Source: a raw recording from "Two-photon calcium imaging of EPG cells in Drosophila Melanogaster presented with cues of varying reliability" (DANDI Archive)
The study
The authors image EPG head-direction (compass) neurons in head-fixed Drosophila walking on an air-supported ball, with a bright stripe and/or wind as direction cues, to ask how cue reliability shapes the heading signal and how cues are combined and learned.

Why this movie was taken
One of many recordings; this block had the stripe as only cue, in closed loop (it moves with the fly's turns), before stripe and wind were paired. Adult female, fly 42, 60D05/GCaMP7f; GCaMP7f brightens with calcium. Two-photon view of the protocerebral bridge, running across the frame; each half maps all directions. Top: fluorescence. Bottom: same view, rise above each pixel's 20th percentile in this clip; leftover brain movement also shows. Mean of 12 planes (depth lost), 3 volumes averaged per frame, about 0.33 s apart, 0 to 59.48 s; in-plane motion corrected, smoothed, fixed contrast. The picture is rotated and possibly mirrored; scale unrecorded. Stripe and fly are not shown. Recorded cumulative heading: 0° at 0 s, -46 at 6 s, -22 at 7.5 s, -90 at 16.5 s, -92 at 21 s, -34 at 22.5 s, -67 at 25.5 s, -47 at 30-33 s, 11 at 42 s, 53 at 46.5 s, 102 at 52.5 s, 85 at 58.5 s.

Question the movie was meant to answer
How is EPG activity distributed along the bridge over time, and does it relate to the fly's turning?

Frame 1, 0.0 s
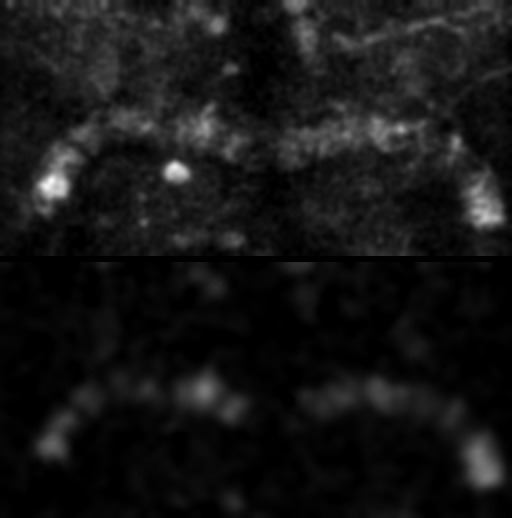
EPG neurons form the fly's compass. From other work, each extends dendrites into a wedge of the ring-shaped ellipsoid body and sends an axon to one glomerulus of the protocerebral bridge (PMC5440168). Recurrent excitation and broad inhibition hold one bump of activity on the ring, which the bridge carries as two copies, one per half. Because the halves repeat the same map, the copies should travel in the same direction along the bridge, each re-entering at the opposite end of its half. Self-motion signals shift the bump, while visual ring-neuron input ties it to the stripe through plastic inhibition (PMC12724720). This block tests how well the compass follows turning with the stripe alone.

At the start, EPG axons are active in both halves, but modestly and broadly. I call the half above the compact bright body the first half. Calcium is raised most at the second half's lateral tip and in the first half's patches toward the midline, with weaker rises at the first half's own tip and along the middle of the second half. This fits paired bumps near the map's wrap-around point, but so broad that the heading signal is poorly defined. The bright body, probably a soma or neurite, nearly vanishes from the baseline-subtracted view, so its signal is currently near its own baseline. One frame cannot link activity to heading.

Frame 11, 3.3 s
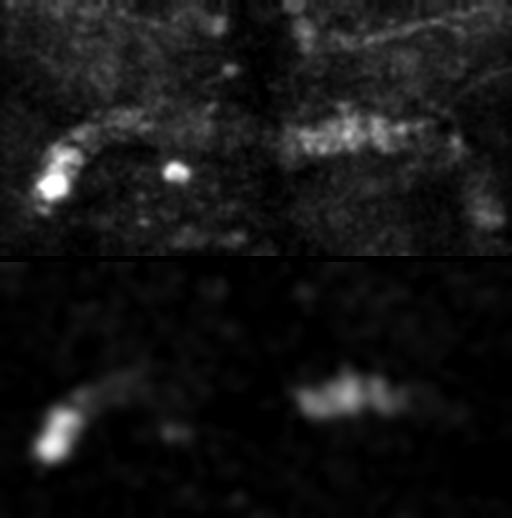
The EPG network has settled on one sharper heading estimate, just past the map's wrap-around point, with a copy in each half. Calcium is now strong at the first half's lateral tip and in the second half's medial stretch, while the opposite ends have fallen close to baseline. Since both halves repeat the same map, these changes amount to one shift across the seam, not two separate jumps, which supports the earlier reading.

The crossing was not steady. The pair leaned toward its present side by 0.7 to 1.0 s, though still very broad, swung back at 1.6 s, when the opposite ends lit up and the present ones dimmed, then returned and strengthened. Mutual excitation among neighbouring EPGs with broad inhibition elsewhere probably sharpened the winner.

Heading falls steadily in the recorded values, from 0° to -13° at 1.5 s and -22° at 3.0 s, so a turn may drive the net shift. None of these values shows a counter-turn that would explain the swing at 1.6 s; it is probably wobble in a still weak, broad bump, although a turn shorter than the sampling would be missed.

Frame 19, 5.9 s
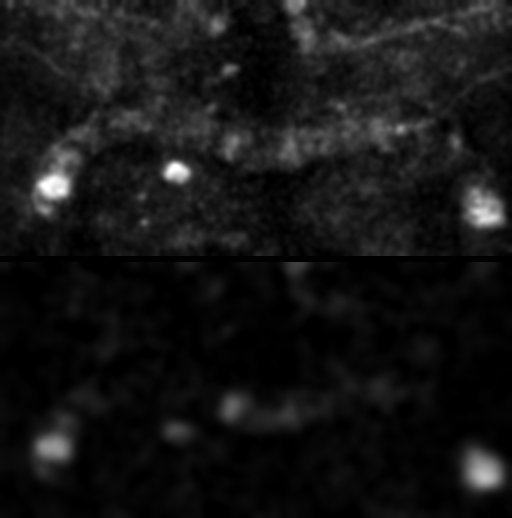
The EPG bump is drawing back to the map's wrap-around point, so the estimate that had looked settled was only transient. The two copies shift in the same direction. In one half, activity withdraws along the arc to its lateral tip and appears next to the midline; in the other, the medial stretch fades while the far lateral tip lights up. This again fits one ring position read out twice.

The move was abrupt. A partial excursion at 4.2 s reversed, the bump strengthened until 5.2 s, and by 5.6 s old and new positions were active together. The first half's tip is now about as active as the second's, so the bump probably straddles the seam, though slow calcium decay could contribute.

Recorded heading falls from -35° at 4.5 s to -46° at 6.0 s, continuing the turn that accompanied the opposite shift before 3.3 s. A turn alone therefore does not explain this retreat; the compass may be unstable, or a brief counter-turn may have been missed. The bump is also much narrower than at 0 s, so that broad start is a poor reference for judging whether the offset between compass and heading has slipped.

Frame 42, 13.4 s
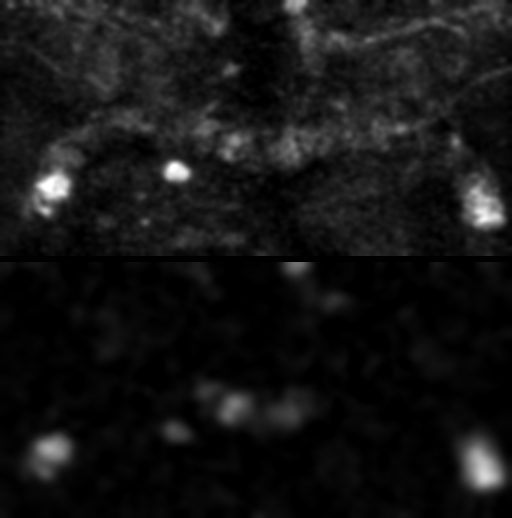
The EPG bump keeps swinging back and forth across the map's seam, crossing roughly every second. It was back on the side of the first half's lateral tip and the other half's medial stretch by 6.2 s, crossed by 7.8–8.2 s, returned by 8.8 s, drew to the seam and the far side at 9.5–10.1 s, and returned by 10.5–10.8 s. It crossed most completely at 11.4–11.8 s, when the first half's tip fell nearly to baseline, came back by 12.7 s, and has left again by 13.4 s.

Now the second half's lateral tip is strong, and the first half is active mainly beside the midline, with a faint patch farther out. The first half's tip has weakened but persists, while the second half's medial activity has drawn in to the midline. The copies are thus moving together, as one ring shift should.

The first swing has a matching turn: the bump crosses just after heading rises from -46° at 6.0 s to -22° at 7.5 s and returns as heading falls to -47° at 9.0 s. Self-motion and stripe input probably drive that pair. The later swings run while recorded heading changes little (-53° at 10.5 s, -52° at 12.0 s, -64° at 13.5 s), so they reflect either turns too quick for this sampling or an unstable estimate.

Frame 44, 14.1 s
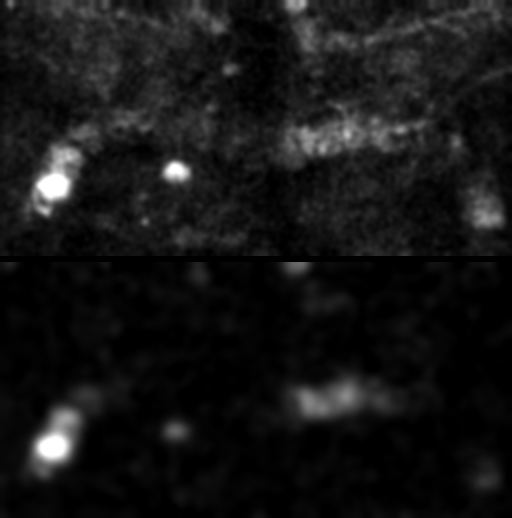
The EPG bump has swung back across the map's seam within 0.7 s, undoing the crossing described last time. By 13.7 s the second half's lateral tip and the first half's medial patch were already dimming, while calcium rose at the first half's tip and in the other half's medial stretch. By 14.1 s the first half's activity reaches inward from its tip, the second half's extends outward from near the midline, and the old positions are weak or near baseline. The copies again move the same way, as one ring shift should.

Newly excited EPGs probably recruit inhibition that silences the previous group; the faint second-half tip may be residual calcium. Recorded heading falls from -64° at 13.5 s to -73° at 15.0 s. The bump also moved this way as heading fell after 7.5 s, so a turn through self-motion and the stripe could contribute. However, the bump shifts by over a glomerulus, about 45° of ring each (PMC5440168), which is more than this slow drift explains; a quicker turn between samples or compass instability must account for the rest.

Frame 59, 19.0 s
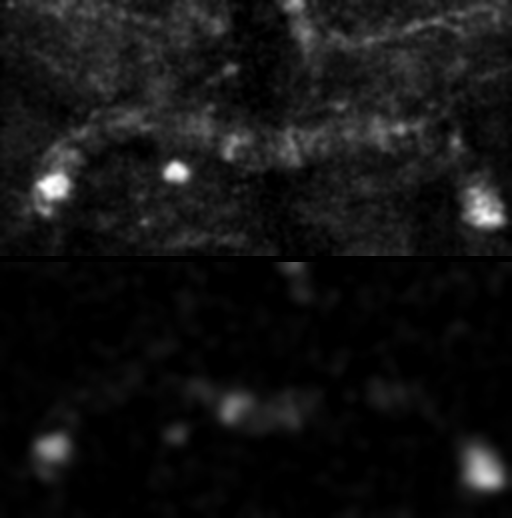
The EPG compass held one side for about 4 s, its longest stay so far, then drew back to and over the map's seam in a single step. From 14.1 to 18.3 s both copies kept to the first half's tip and the other half's medial stretch. They edged together away from the seam, reaching furthest at 16.3–17.3 s, then began to draw back by 18.3 s. Between 18.3 and 18.6 s the second half's lateral tip became strongly active, its medial stretch nearly emptied, and EPG axons beside the midline lit up in the first half; this pattern still holds at 19.0 s. The first half's tip persists, so the bump probably straddles the seam, though slow calcium decay could contribute.

This sequence follows the recorded turning. The bump lies farthest from the seam when heading reaches its low of -90° at 16.5 s, begins to return around -87° at 18.0 s, and crosses as heading rises to -72° at 19.5 s. The direction matches the swings near 7.5–9 s: rising heading carries the bump over the seam toward the second half's tip, falling heading brings it back. The crossing is nevertheless much larger than the sampled 15° turn, so the compass either overshot or followed a faster turn between samples.

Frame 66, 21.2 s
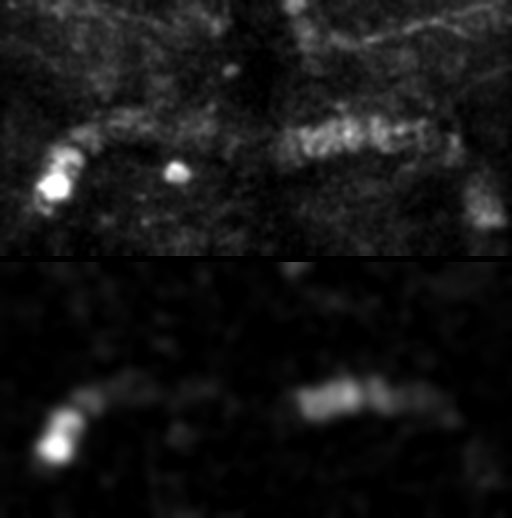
The EPG compass kept its estimate at the map's seam until 20.6 s, then relocated within about 0.6 s. The first half's tip dimmed only partly over 1.6 s, longer than GCaMP7f decay alone should allow, so the bump probably did straddle the seam; residual calcium now looks a weaker explanation at 19.0 s.

At 20.9 s weak calcium spanned most of both halves, including the middle glomeruli, while the old peaks faded. By 21.2 s EPG axons are strongly active at the first half's tip and adjoining arc and in the second half's medial stretch; the second half's tip is near baseline. The middle glomeruli's involvement could mean a fast sweep the long way round the ring, blurred by averaging. More likely the bump briefly broadened, then inhibition let a new peak win just across the seam.

Heading falls from -72° at 19.5 s to -92° at 21.0 s, the direction that has brought the bump to this side before. The turn therefore probably pushed the bump back by the short way, although the shift is again larger than the 20° recorded. A long-way sweep would run against the turn and far exceed it.

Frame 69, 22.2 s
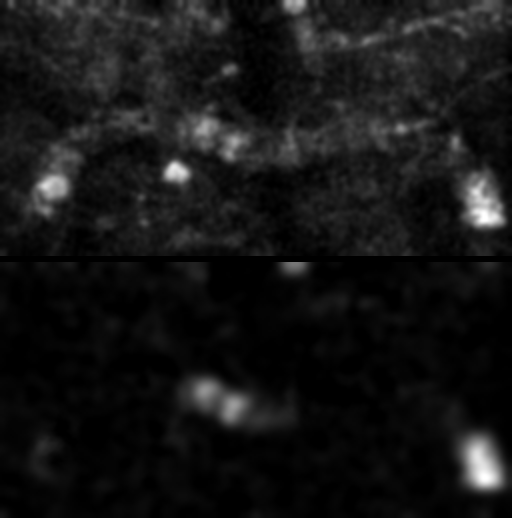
The EPG compass has moved its estimate back over the map's seam, this time apparently by the short route. The first half's activity withdrew along the arc to its lateral tip while, by 21.6 s, weak calcium appeared beside the midline and at the second half's lateral tip. At 21.9 s old and new positions were active together. By 22.2 s the second half's tip and two patches near the midline in the first half dominate, and the middle glomeruli stayed quiet throughout.

The first half's tip fell from strong to near its baseline within one frame, so calcium can clear quickly here; this supports real straddling of the seam at 19.0–20.6 s. Inhibition recruited by the new peak probably helped silence it.

The crossing falls within the recorded turn from -92° at 21.0 s to -34° at 22.5 s, so self-motion and stripe input probably drove it. It repeats the direction seen just after 7.5 s and at 18.6 s, when the bump also crossed toward the second half's tip as heading rose. Three crossings of the same sense with the same turn direction make a real, if noisy, heading signal more likely.

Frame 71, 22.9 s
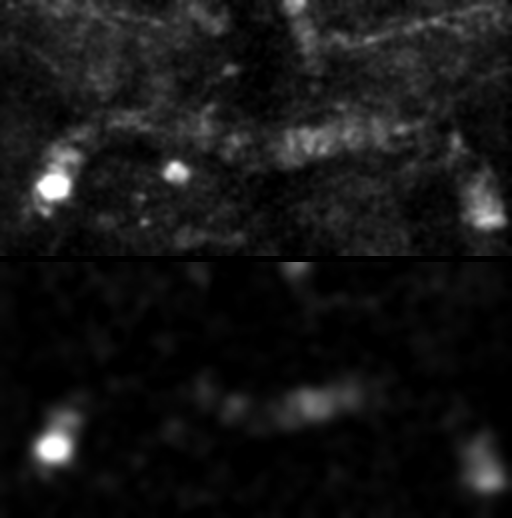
The EPG bump has swung straight back across the map's seam, so the estimate reached at 22.2 s lasted well under a second. At 22.6 s EPG axons at the first half's tip and in the second half's medial stretch were already gaining calcium while the old pair stayed active, making the bump briefly wide across the seam. By 22.9 s the first half's tip dominates, the midline patches there have nearly faded, and the second half's tip is much dimmer. The middle of the first half stayed quiet, favouring the short route again. Inhibition recruited by the new peak probably suppresses the old one; what remains may be residual calcium or a bump still straddling the seam.

Recorded heading barely changes across the return, from -34° at 22.5 s to -37° at 24.0 s, so the values show no counter-turn large enough to explain it. The bump may have overshot during the fast turn just before and then relaxed toward the seam, or the fly may itself have swung past -34° and back between samples.

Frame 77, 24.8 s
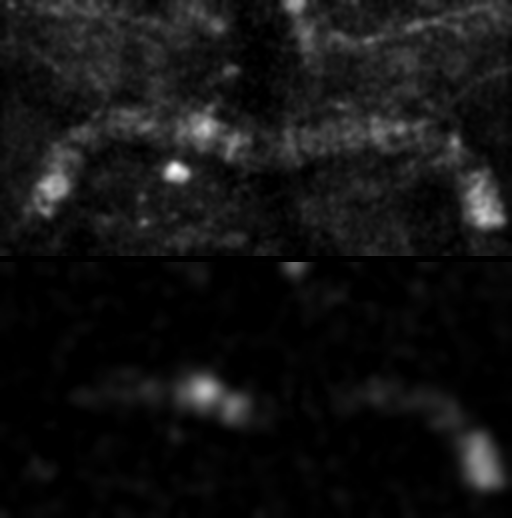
The EPG compass held its estimate at the map's seam for about a second, then relocated within roughly 0.6 s. The second half's lateral tip dimmed further at 23.2 s but brightened again by 23.5 s, alongside the midline patch in the first half. This favours real straddling over the residual calcium I allowed at 22.9 s.

At 24.2 s weak calcium appeared through the middle glomeruli, and by 24.5 s it spanned most of both halves while the first half's tip faded. By 24.8 s that tip is near baseline, and activity concentrates in two patches near the midline there and at the second half's tip. Faint activity lags on the side a long-way sweep would have left, mirroring 21.2 s in the opposite direction. The bump could instead have flattened briefly, then re-formed as inhibition cleared the rest.

Recorded heading falls from -37° at 24.0 s to -67° at 25.5 s. Falling heading has so far brought the bump toward the first half's tip, and it has just left there, so this relocation runs against the recorded turn. An unstable, briefly broad estimate therefore explains it better, unless the fly made a short counter-turn between samples.

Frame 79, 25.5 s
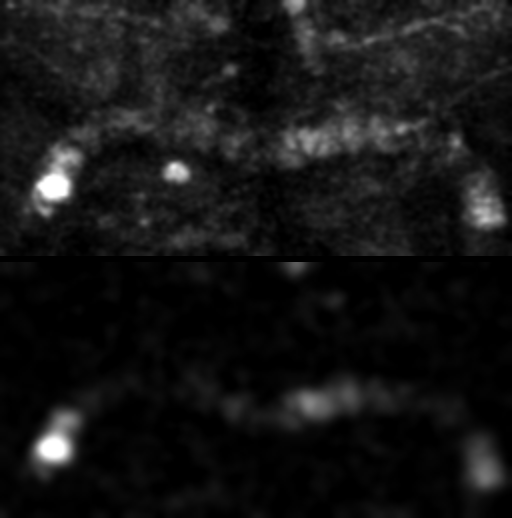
The EPG compass has thrown out the estimate it reached at 24.8 s and returned to the map's seam within 0.7 s. By 25.2 s calcium had jumped at the first half's lateral tip and adjoining arc and in the second half's medial stretch, while the two midline patches in the first half collapsed. By 25.5 s the tip and the arc beside it are very strong while weak activity farther inward fades, so the bump has narrowed near the seam, probably through local excitation and broad inhibition. The second half's tip and the first half's innermost patch stay weakly active, which fits partial straddling.

That innermost patch outlasting its outer neighbour favours the short route, but faint activity through the middle glomeruli, already present at 24.8 s, leaves this open. Leaving and returning within about a second makes the flatten-and-re-form alternative at 24.8 s more attractive than a full sweep.

The return brings the bump to where falling heading has carried it before, and heading has just dropped from -37° at 24.0 s to -67°. The turn probably set the final position, with the excursion a brief failure on the way.

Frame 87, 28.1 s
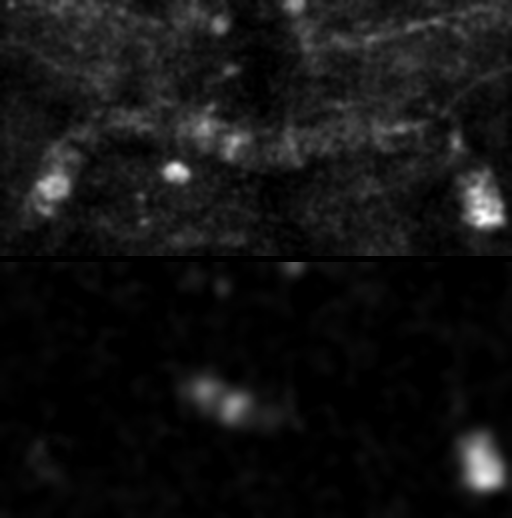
The EPG compass held one estimate for over a second, then crossed the map's seam again by the short route. From 25.8 to 26.8 s the pair edged away from the seam: calcium spread inward from the first half's tip, the second half kept its medial stretch, and its lateral tip fell to near baseline. That quick loss means the weak tip at 25.5 s could have been residual calcium rather than the straddling I favoured.

By 27.1 s the arc was dimming, and by 27.8 s old and new positions were active together around the seam while the middle glomeruli stayed quiet. Now the first half's tip is near baseline, and two patches near the midline pair with a strong second-half tip, probably as inhibition finishes clearing the old peak.

Heading goes from -67° at 25.5 s to -47° by 30 s, the same turn direction as the 22.2 s crossing. However, the shift spans several glomeruli, probably more than 20° alone explains, so an unrecorded brief turn or unstable coding remains possible.

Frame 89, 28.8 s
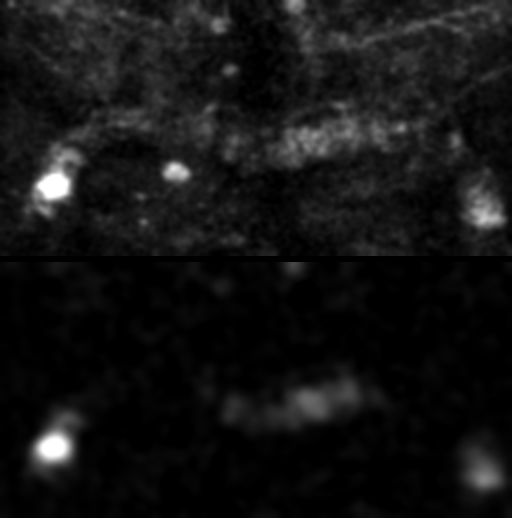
The EPG bump has swung back across the map's seam, so the estimate reached at 28.1 s lasted well under a second. By 28.4 s calcium had jumped from near baseline to very strong at the first half's lateral tip and was rising in the second half's medial stretch, while the old pair remained partly active. By 28.8 s that medial stretch is stronger, activity begins to reach inward from the first half's tip, and the second half's tip has dimmed.

The old peak fades from its trailing side: the outer midline patch in the first half went before the inner one, and the second half's tip lost its inward part first. With the first half's middle glomeruli quiet, this favours the short route. What remains could be straddling or residual calcium.

Recorded heading is -50° at 28.5 s and -47° at 30.0 s, so no counter-turn accompanies the return. The crossing at 28.1 s probably began with the turn, from -61° at 27.0 s, but overshot and relaxed, much as at 22.2–22.9 s; a quick turn between samples remains possible.

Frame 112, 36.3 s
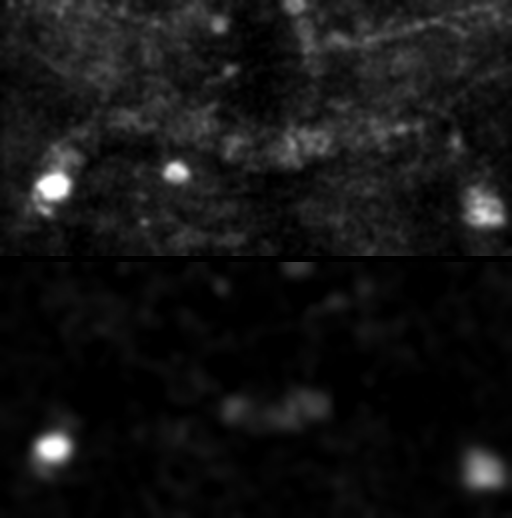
The EPG network lets its compass signal fade while the heading barely changes, then quickly restores it. From 28.8 to 34.0 s calcium sinks, with flickers, at the first half's lateral tip and in the second half's medial stretch, with no comparable new peak. The second half's tip changes less, so the weak remnant draws in around the seam. The fade lasts several seconds, too long for GCaMP7f decay alone. The body beneath the bridge stays bright; surrounding tissue dims only about a tenth, while the first half's tip loses about a third. A small focus change may add to the fade but cannot explain most of it.

Recorded heading is -47° at 30.0, 31.5 and 33.0 s, so the fly was probably standing still. In other work EPG bump amplitude falls with slower turning (PMC5440168). The bump's position also stays steadier than during the earlier crossings, although not fixed. This makes purely spontaneous instability a weaker explanation for those crossings.

The bump is strong again on its earlier side by 34.6 s, within 0.7 s, probably as walking resumes; heading is then -51°. By 36.3 s the medial activity has drawn inward and the second half's tip has brightened, so the bump straddles the seam. Heading is still -48° at 36.0 s, so this shift precedes any recorded turn.

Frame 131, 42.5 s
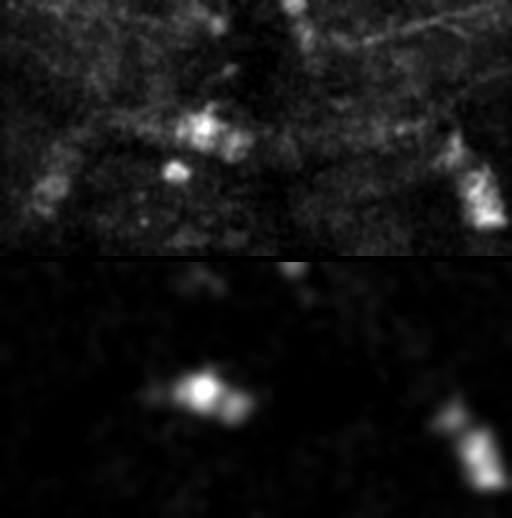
The EPG compass crosses the map's seam, swings back, then crosses again and travels further. At 36.6–36.9 s calcium falls to baseline at the first half's tip while the second half's tip and the first half's midline patches gain. The first tip partly recovers at 37.6 s and empties again at 38.2 s. By 39.2 s that is undone, with the first half's tip and the second half's medial stretch active again. The bump then straddles the seam at 40.5 s and completes the crossing by 40.9 s.

From 41.8 to 42.5 s it advances further: the first half's outer midline patch comes to outshine the inner one, and the second half's activity extends inward along its arc. The middle glomeruli stay quiet, favouring a short, stepwise shift with both copies moving together.

Heading rises from -48° at 36.0 s to -21° at 40.5 s and 11° at 42.0 s, and the final crossing and advance fall in the fastest part of that turn. If each glomerulus covers about 45° (PMC5440168), a move of one to two glomeruli is similar in size, and its direction matches the crossings after 7.5 s and at 18.6 and 22.2 s. Turning therefore probably drives it through self-motion and stripe input, though no counter-turn appears near the reversal at 39.2 s (-33° at 39.0 s). The stronger final bump would also fit renewed walking.

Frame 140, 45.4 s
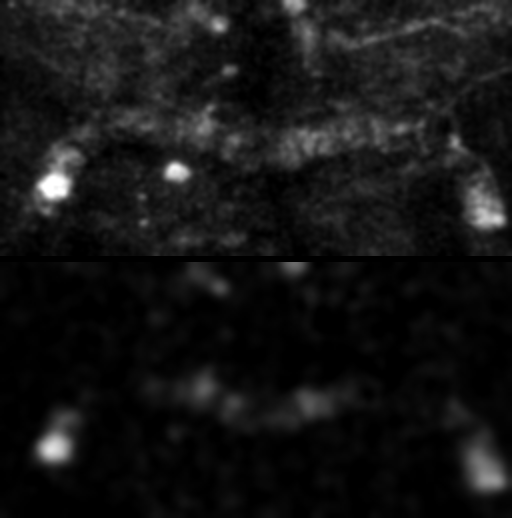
The EPG compass first drifts slowly back toward the map's seam, then jumps to straddle it, undoing the advance of the last note. From 42.5 to 45.1 s the outer midline patch in the first half loses calcium while the inner one holds, and the second half's activity withdraws from its arc into its tip. Weak calcium has spread into that half's innermost glomeruli by 45.1 s. By 45.4 s EPG axons at the first half's tip have gone from near baseline to strongly active, joined by a fainter rise in the second half's medial stretch, while the old pair dims but persists. This stepwise retreat, with the first half's middle glomeruli nearly silent, favours the short route and a bump now wide across the seam.

Heading dips slightly, from 11° at 42.0 s to 4° at 43.5 s, then rises to 29° at 45.0 s and 53° at 46.5 s. Rising heading has usually carried the bump the other way, so the retreat after 43.5 s runs against a sustained recorded turn. A missed counter-turn could explain the jump but hardly the slow drift. More likely the compass is slipping relative to the stripe, so that the same ring position now stands for a different heading.

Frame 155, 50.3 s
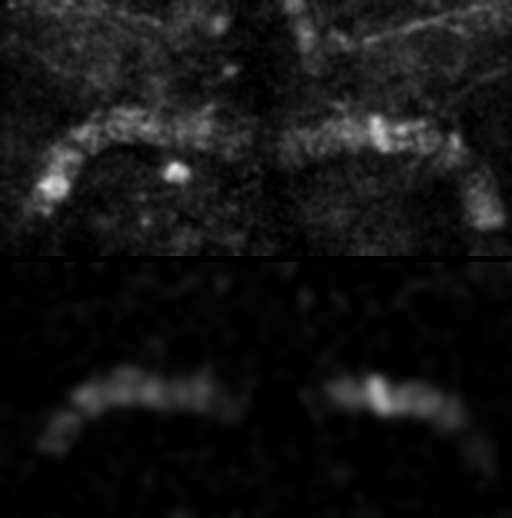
The EPG compass loses its sharp estimate at the map's seam and becomes active toward the opposite side of the ring, after several more reversals. The retreat at 45.4 s is undone by 46.7–47.1 s, with the first half's tip near baseline and its midline patches paired with the second half's tip. The bump swings back by 47.7 s, weaker and wider, and by 49.3 s favours the midline patches and second half's tip once more. Then, within one frame, those peaks shrink: at 49.7 s calcium spans the middle glomeruli of both halves. The first half's tip and the second half's medial stretch gain until 50.0 s and fade by 50.3 s, when a distinct peak stands midway along the second half.

The broad signal may reflect fast movement blurred by averaging, or a bump that flattens before re-forming elsewhere. No clean moving edge is visible, so the route is uncertain.

Heading is 53° at 46.5 s, 51° at 48.0 s and 80° at 49.5 s, so the shift by 49.3 s goes with a turn in the usual direction. The larger move after 49.7 s does not fit: heading next falls only to 64° at 51.0 s, far too little for a jump to the other side of the ring. A slipped or resetting offset is the likelier cause.

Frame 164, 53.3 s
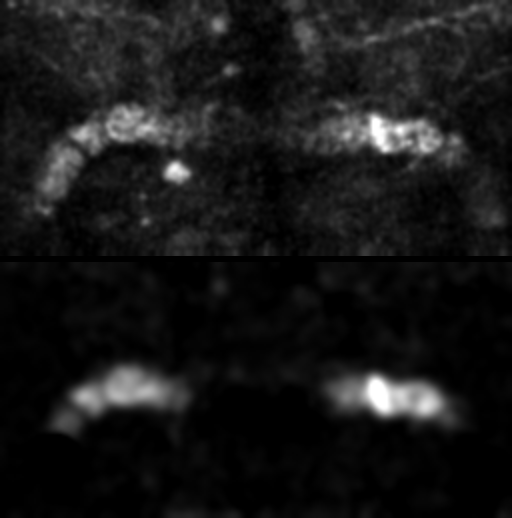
The EPG network has consolidated one strong heading estimate on the side of the ring opposite the seam, but only after hesitating. From 50.7 to 51.3 s the pair drew back, with calcium rising at the first half's tip and the second half's medial end. From 51.6 s both copies moved away from the seam again, inward from the first half's tip and outward in the second, as one ring shift should. By 53.3 s both tips and the midline ends are near baseline, while the middle glomeruli are strongly active.

This growing, narrowing bump probably reflects local excitation winning over broad inhibition, perhaps helped by movement. The wide state lasted over a second, so motion blur alone is a poor explanation; a bump that flattened and then re-formed fits better.

Heading rises from 64° at 51.0 s to 102° at 52.5 s as the bump makes its final move. That move runs opposite to the usual one: before about 43 s, rising heading carried the bump the other way around the ring. The compass is therefore not simply following this turn. It has probably re-formed with a new offset between ring position and heading, perhaps pulled there by stripe input.

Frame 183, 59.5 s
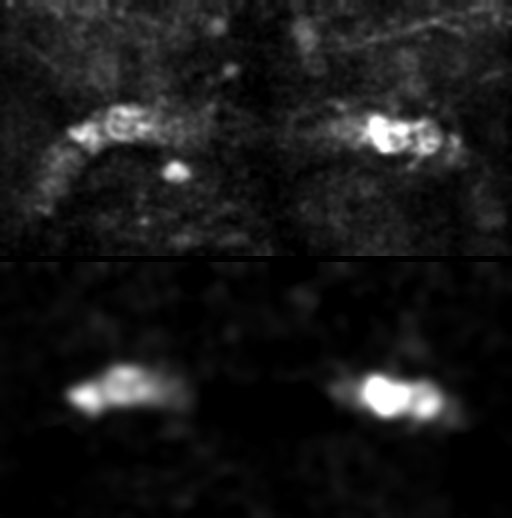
The EPG network now holds one heading estimate for about 6 s, on the side of the ring opposite the seam. Both tips stay near baseline throughout, with no further crossing. The second half's peak strengthens gradually, while the first half's changes little until the last frame, so local excitation with broad inhibition is probably sustaining the bump more than amplifying it.

Within this hold the bump makes two small, brief excursions. At 54.6 s and again near 58.8 s, activity in the first half reaches closer to the midline and in the second half spreads outward, then each time draws back and narrows. By 59.5 s calcium has risen most in the first half's outer active patch and on the inner side of the second half's peak, completing the second return.

Heading stays between 83° and 104°, so a steady bump is what a working compass should give. The excursions even follow its details: each comes about half a second after or beside a low value (83° at 54.0 s, 85° at 58.5 s), and the bump lies back toward the first half's tip around 104° at 57.0 s. That is the direction seen before 43 s, so turning probably moves the bump again, now with a different but stable offset.

